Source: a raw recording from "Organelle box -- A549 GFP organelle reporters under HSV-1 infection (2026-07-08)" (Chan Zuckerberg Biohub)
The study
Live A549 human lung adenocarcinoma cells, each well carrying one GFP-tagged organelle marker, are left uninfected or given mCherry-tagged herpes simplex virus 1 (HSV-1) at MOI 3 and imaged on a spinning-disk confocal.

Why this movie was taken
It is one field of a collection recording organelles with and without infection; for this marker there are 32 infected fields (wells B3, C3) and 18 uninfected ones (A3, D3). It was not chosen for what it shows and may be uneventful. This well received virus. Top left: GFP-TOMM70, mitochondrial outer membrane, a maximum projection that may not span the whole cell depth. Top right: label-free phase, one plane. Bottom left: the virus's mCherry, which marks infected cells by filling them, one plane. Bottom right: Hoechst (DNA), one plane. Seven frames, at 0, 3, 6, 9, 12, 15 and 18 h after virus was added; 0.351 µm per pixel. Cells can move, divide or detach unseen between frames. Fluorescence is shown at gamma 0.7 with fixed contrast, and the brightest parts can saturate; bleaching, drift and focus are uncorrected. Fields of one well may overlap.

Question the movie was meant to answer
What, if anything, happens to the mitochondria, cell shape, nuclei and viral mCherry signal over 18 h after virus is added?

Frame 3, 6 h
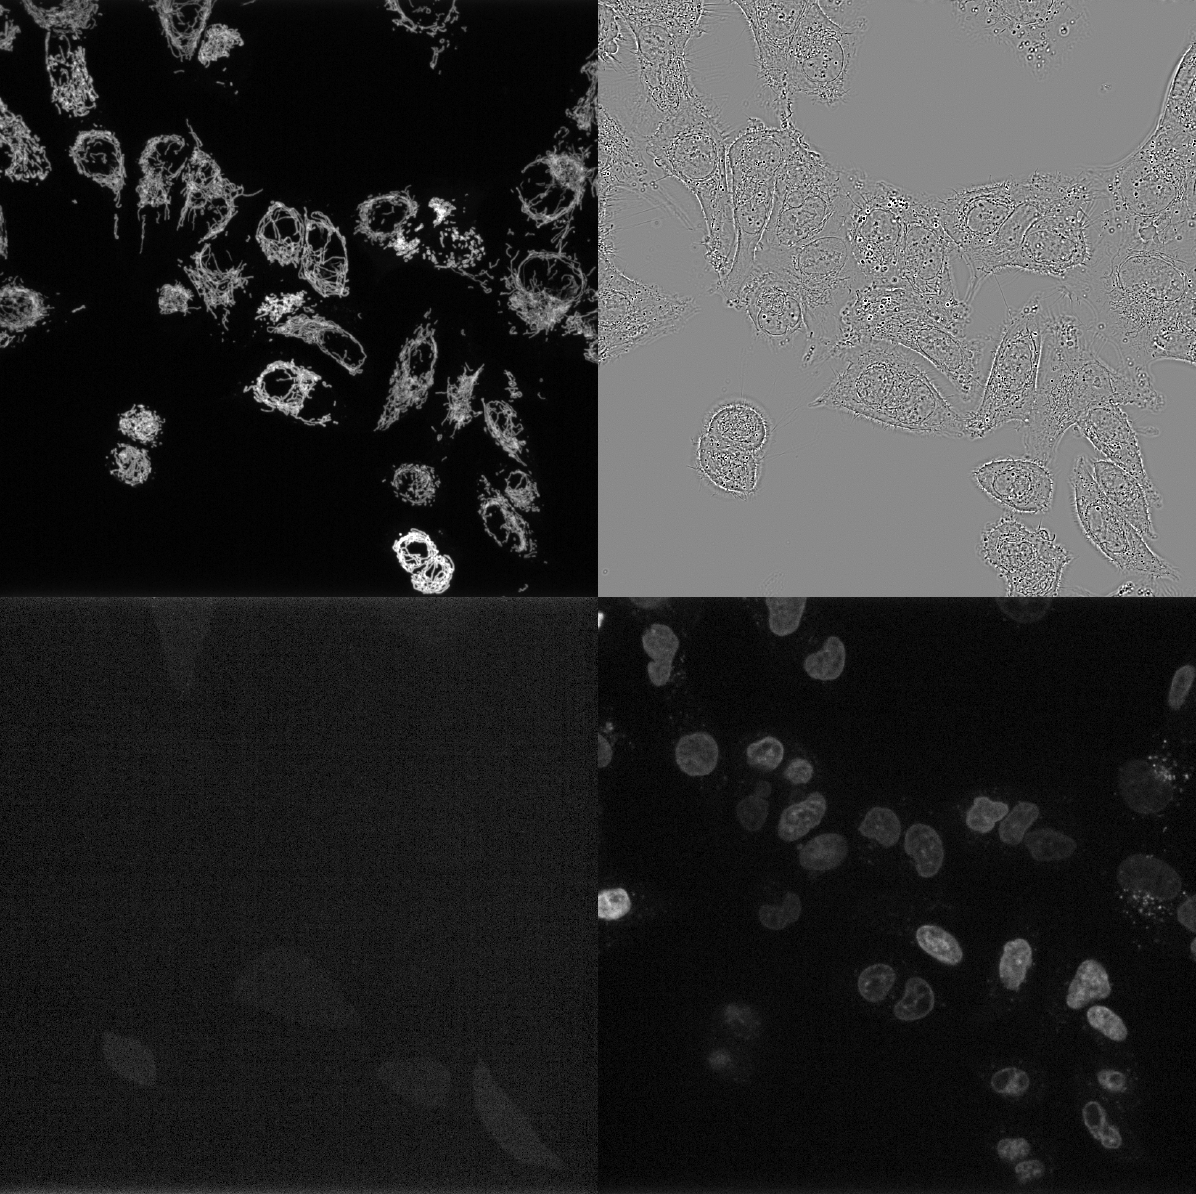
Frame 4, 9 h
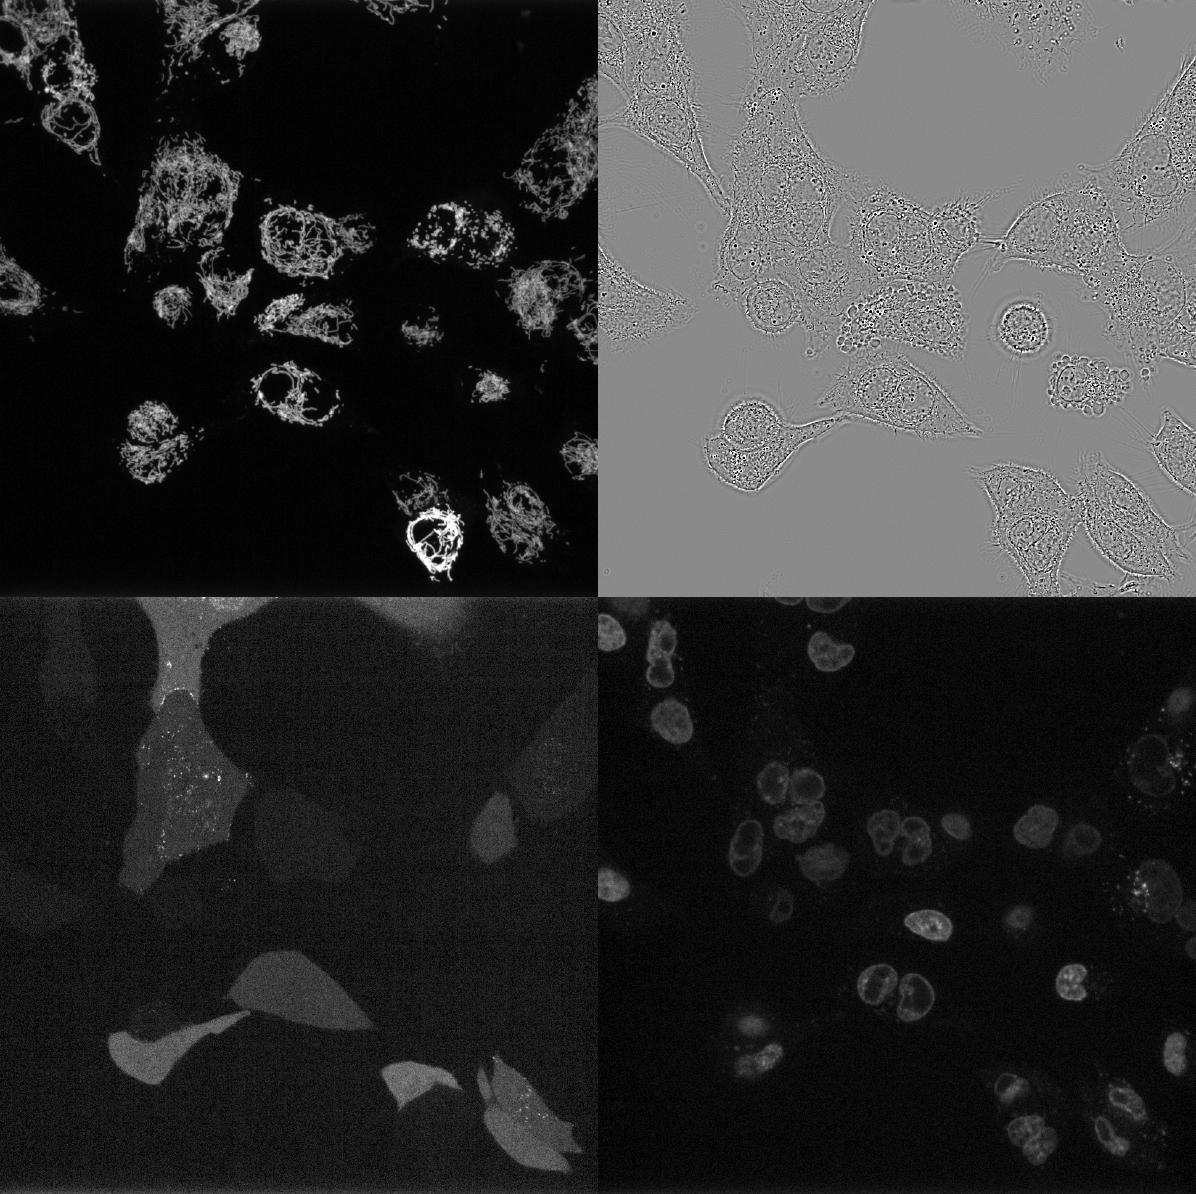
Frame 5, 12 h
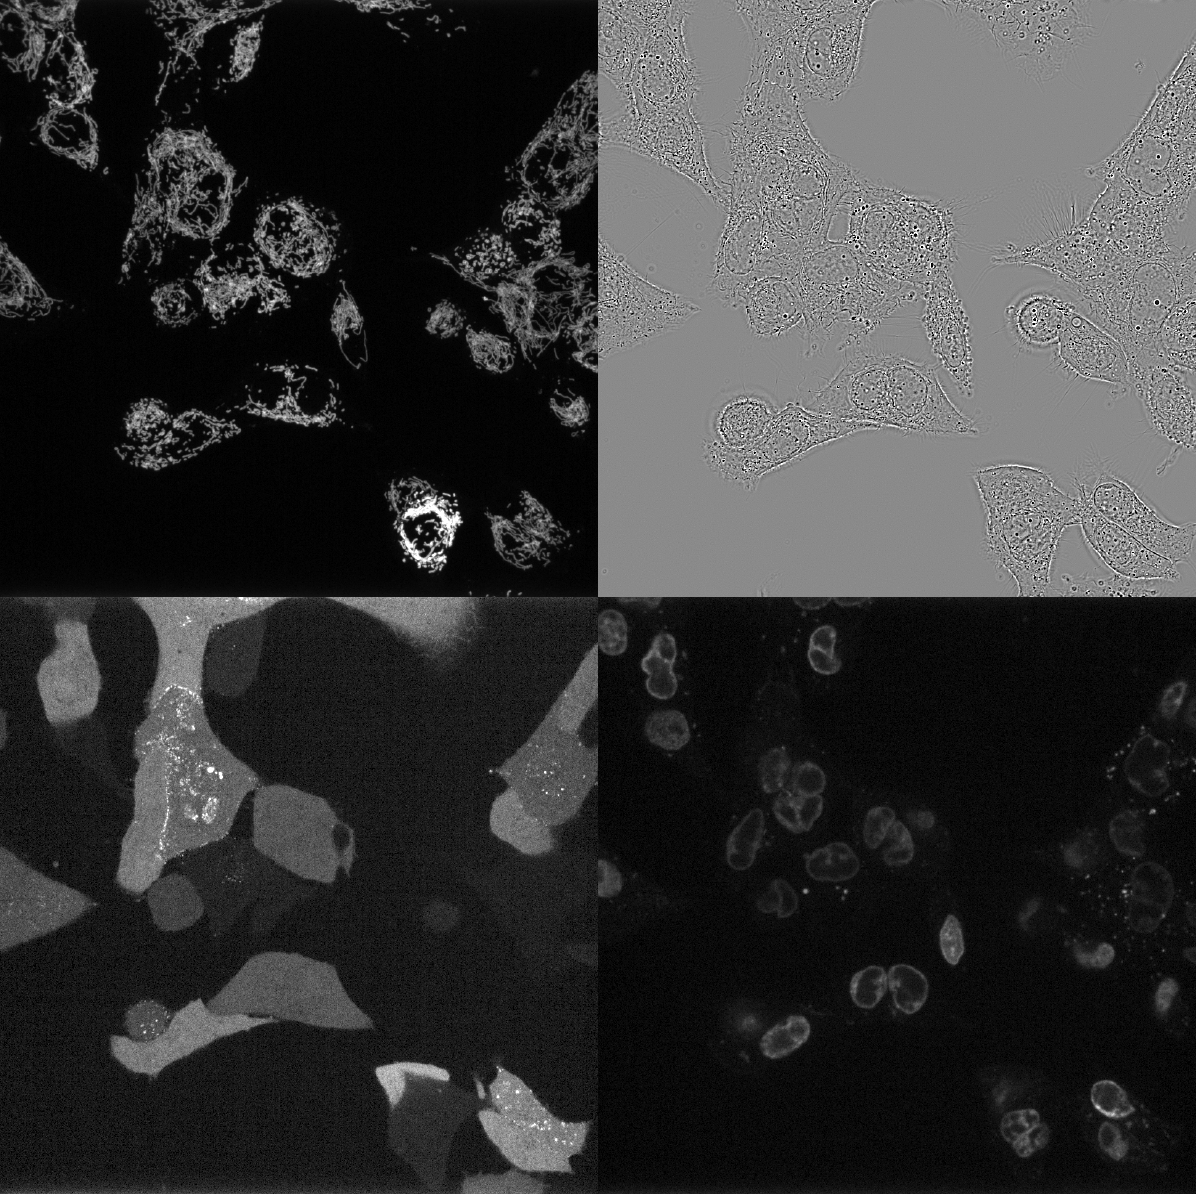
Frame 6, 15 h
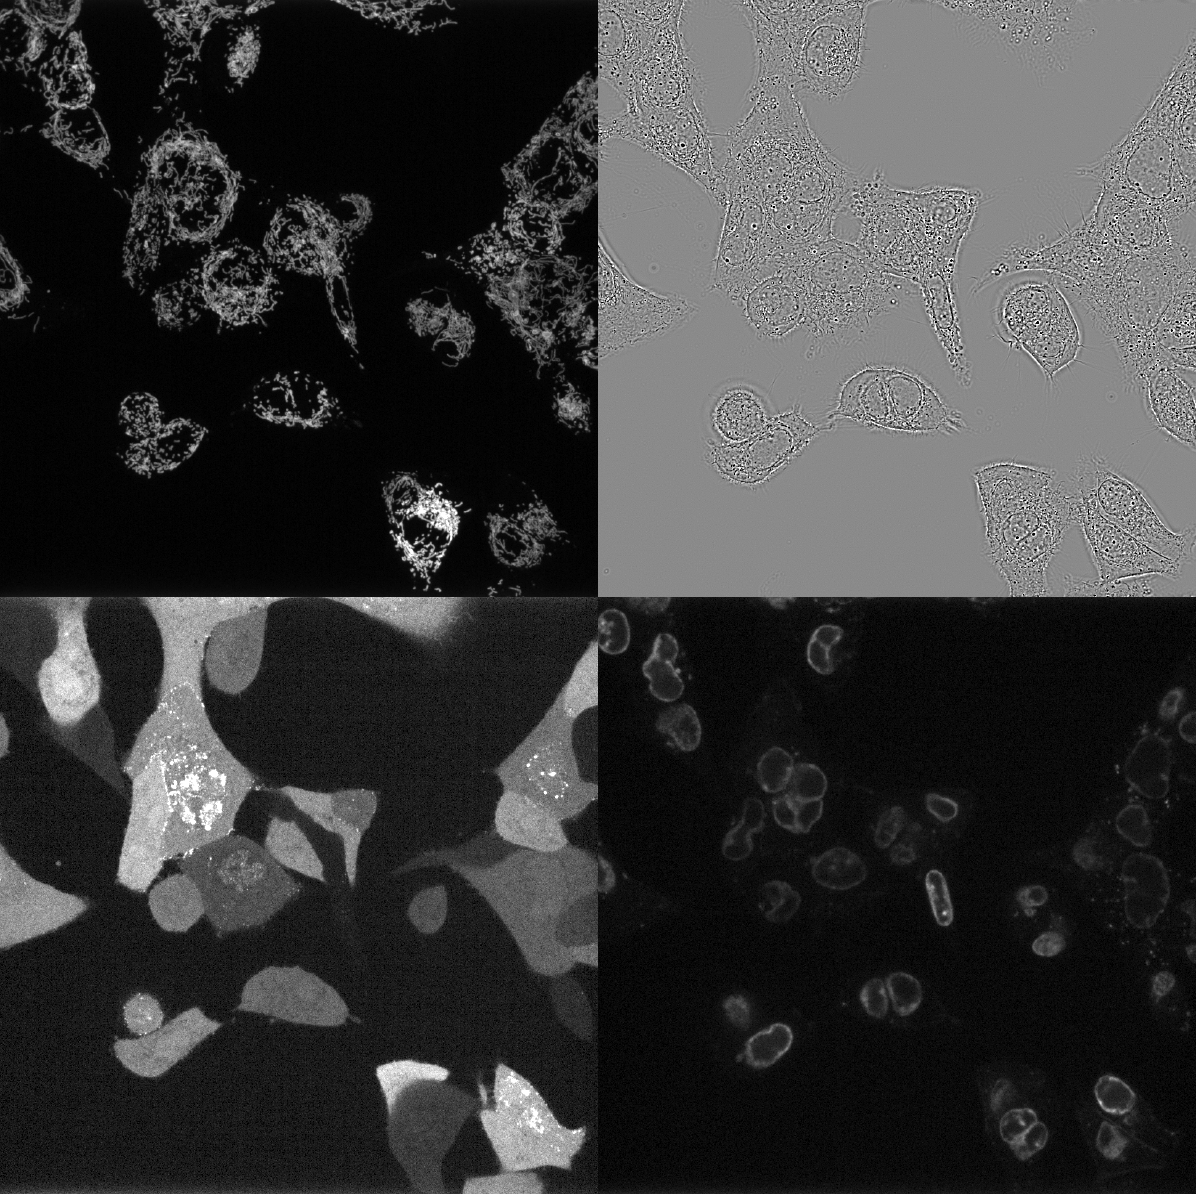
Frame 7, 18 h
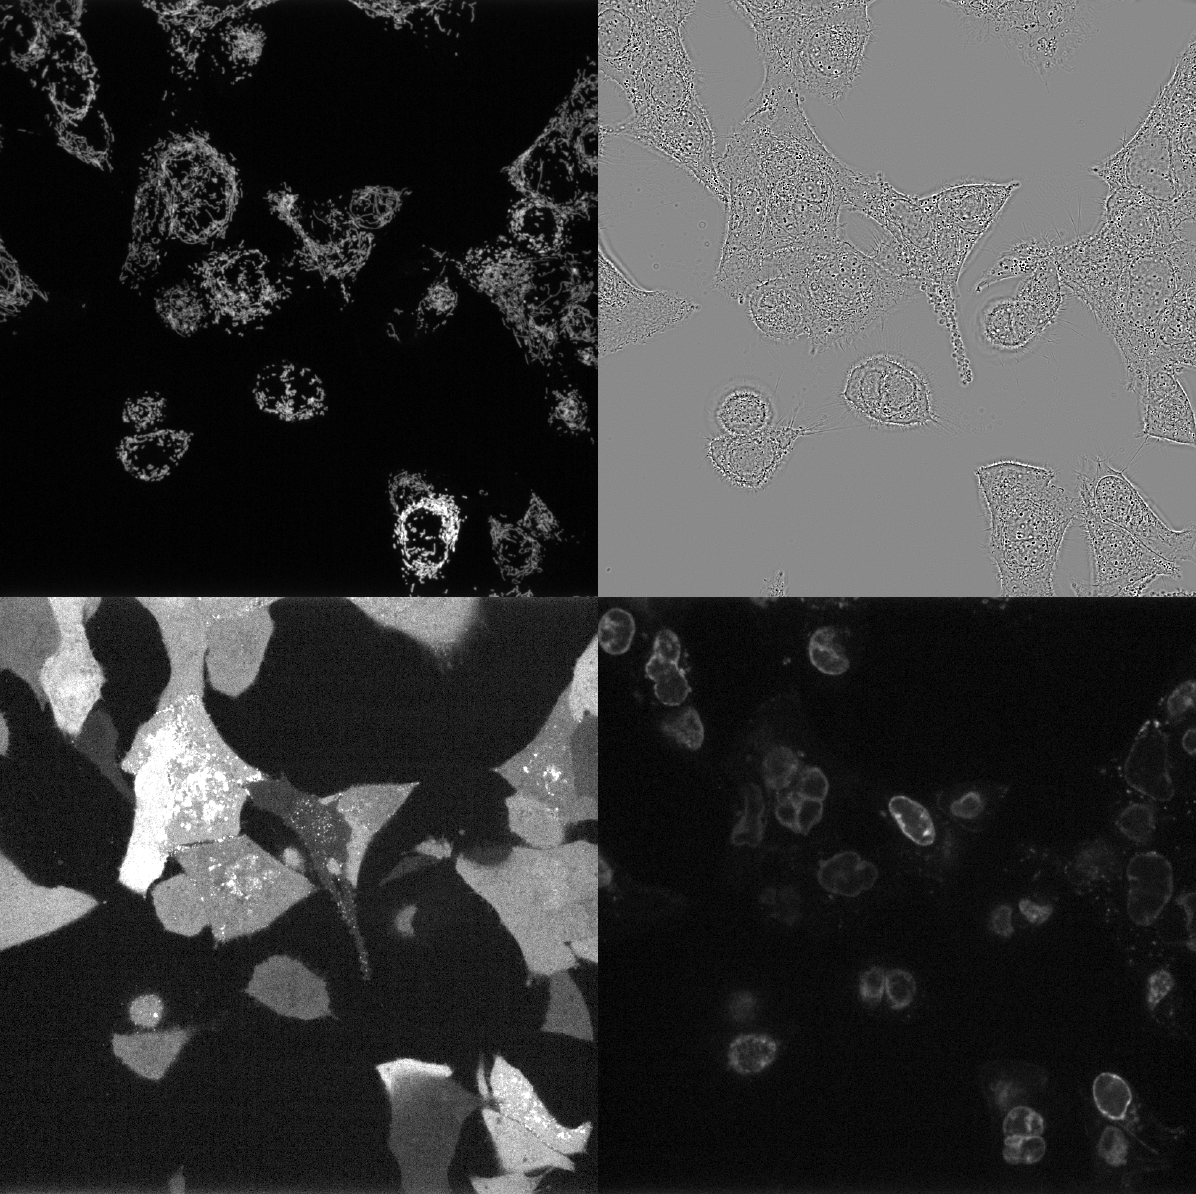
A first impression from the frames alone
An infected cell pushes across two neighbours and moves its remodelled nucleus into the leading part. Seen: the spindle cell is barely reporter-positive, gains a chromatin-rimmed nucleus by 15 h, and a dark band continuous with it divides the bright central pair. By 18 h its nucleus lies about 29 µm further along (notes), with mitochondria beside it and a trailing process nearly free of them. Known: HSV-1 rearranges the cytoskeleton, and nuclei can be carried by microtubule motors or actomyosin. Inference: this cell remains strongly motile while its nucleus is remodelled, at a time when the binucleate cell is contracting. It may have been squeezing between, over or under the pair.

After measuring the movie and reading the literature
One infected cell's remodelled nucleus slides past neighbour
In one virus-infected lung cancer cell, a nucleus whose DNA had already been pushed to its rim moved about 29 µm in three hours while the tail tip stayed put, across a place where bright infected neighbour material had been divided in the image plane.

What could not be tested comes first. There are no frames between 3 h points, reporter and DNA are single planes, and nothing reports force or cytoskeleton. Pushing, squeezing and the cell's route are therefore not shown. The finding is one event in one cell; 0 of 3 other infected movies showed the like by eye.

The event itself is real. A spindle-shaped A549 cell with no reporter above background at 12 h acquires a chromatin rim by 15 h (rim/core 0.74 to 1.44) and a clear reporter by 18 h. Its nucleus moves about 16 µm from 12 to 15 h and 29 µm from 15 to 18 h, with negligible drift. The rim precedes the long step. The tail tip stays put, and in one fixed box the tail's mitochondrial signal falls from 5.28 to zero. Nuclei around it were accounted for: two nearby cells were dim enough in reporter to be alternatives, but each has a plausible successor.

At 15 h a dark band divides bright reporter material. It contains mitochondria in projection, so an empty gap is unlikely, though a maximum projection can overlay cells at different depths. The pieces on either side match in brightness (419 and 412), which suggests that one binucleate neighbour is crossed and not two. That is not proof: in another field two cells with uniform reporter at 12 h became distinct by 15 h. Dense mitochondria of the neighbour overlap the band, so the spindle may lie over or under it. By 18 h the neighbour's nuclei have left the plane and its left piece is reduced to blobs. The spindle nucleus may have entered space already vacated.

The front-first, nucleus-second sequence is known from neurons and needs no viral mechanism. Late infected nuclei appear slower as a group: median 12-18 h step 2.6 µm (153 of 182 linked, four movies) against 4.3 µm (184 of 196, two movies); early medians were 4.7 and 4.3 µm. Per-movie late medians were 2.4-3.5 and 4.1-4.5 µm, and this field was the fastest infected one. Fewer infected nuclei were linked and the spindle's longest step was missed, so the contrast is descriptive. It gives no support to virus-enhanced motility.

The nearest paper opened reports softer nuclei and reduced nesprin tension during HSV-1 infection of Vero cells. What remains new is one example of a rimmed nucleus still translocating far. The dataset has no paper.

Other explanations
These answer different questions, so they do not sum to one.
Who made the space: neighbour retracted, rounded, moved in depth or fragmented and the nucleus entered freed space, about 50%. For: shrinking left piece and lost nuclei by 18 h. Against: at 15 h the band was present while both neighbour nuclei were still there.
Geometry: spindle lay over or under the neighbour and did not separate it, about 60%. For: mitochondria of the binucleate cell form one oval overlapping the band in the 15 h projection. Against: mCherry shows full exclusion in the one plane imaged.
Number of neighbours: band crosses one cell, about 70%. For: the two bright pieces match (419 and 412; small right-hand cell 244). Against: equal brightness does not prove one cell; in field_C_3_10 two cells look uniform at 12 h and are distinct by 15 h.
18 h nucleus belongs to another cell: about 5% (a check accounting; no frames between).
Band is an empty gap between separating cells: about 5%. Mitochondria fill it in projection, but projection could place those of a cell above there.
Drift or splice: under 1%.
Infection increases motility: about 5%.

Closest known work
Nearest opened: PMC12818678 (passages), Nucleus softens during herpesvirus infection. Same: HSV-1 nuclei with chromatin at the periphery, nucleus-cytoskeleton coupling. It reports lower SUN2, nesprin tension and cell contact area in Vero cells at 8-12 h. Differs: the passages read report no long nuclear translocation or cell migration. Left as new: one A549 example of a long move by a rimmed nucleus.
PMC5676043 (passages): cell velocity and density at infection predict HSV-1 gene expression; motility before reporter onset, not late nuclear movement.
PMC7490296 (passages): neurons extend a leading process, then translocate the soma. Same two-step form, uninfected neurons.
PMC5850386 (passages): alphaherpesvirus cytoskeleton review; passages read did not describe this.
PMC6015082 (not opened, search text only): LINC complex in confined tumour-cell migration.

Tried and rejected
First nuclear linker mislinked the spindle itself; discarded. The stricter linker found the 12-15 h step (16.5 µm) but missed the 15-18 h step, so it fails on the key positive case. Three of its largest infected links (27.7, 23.6, 18.0 µm) were checked by eye and are wrong; control long links were not checked. Its long-step tail is therefore not used as evidence.
An earlier statement that every neighbour at 15 h outshone the 18 h spindle cell is withdrawn: two nearby cells were dimmer (174 and 41 against 211); both have successors.
mCherry threshold 60 failed to isolate the pieces. Tail tip at 9 and 12 h was not isolated. Transfer of reporter debris from the neighbour was not pursued: similar puncta occur in other infected cells. Ten searches found no paper on this event; search covers titles and abstracts of open papers only.

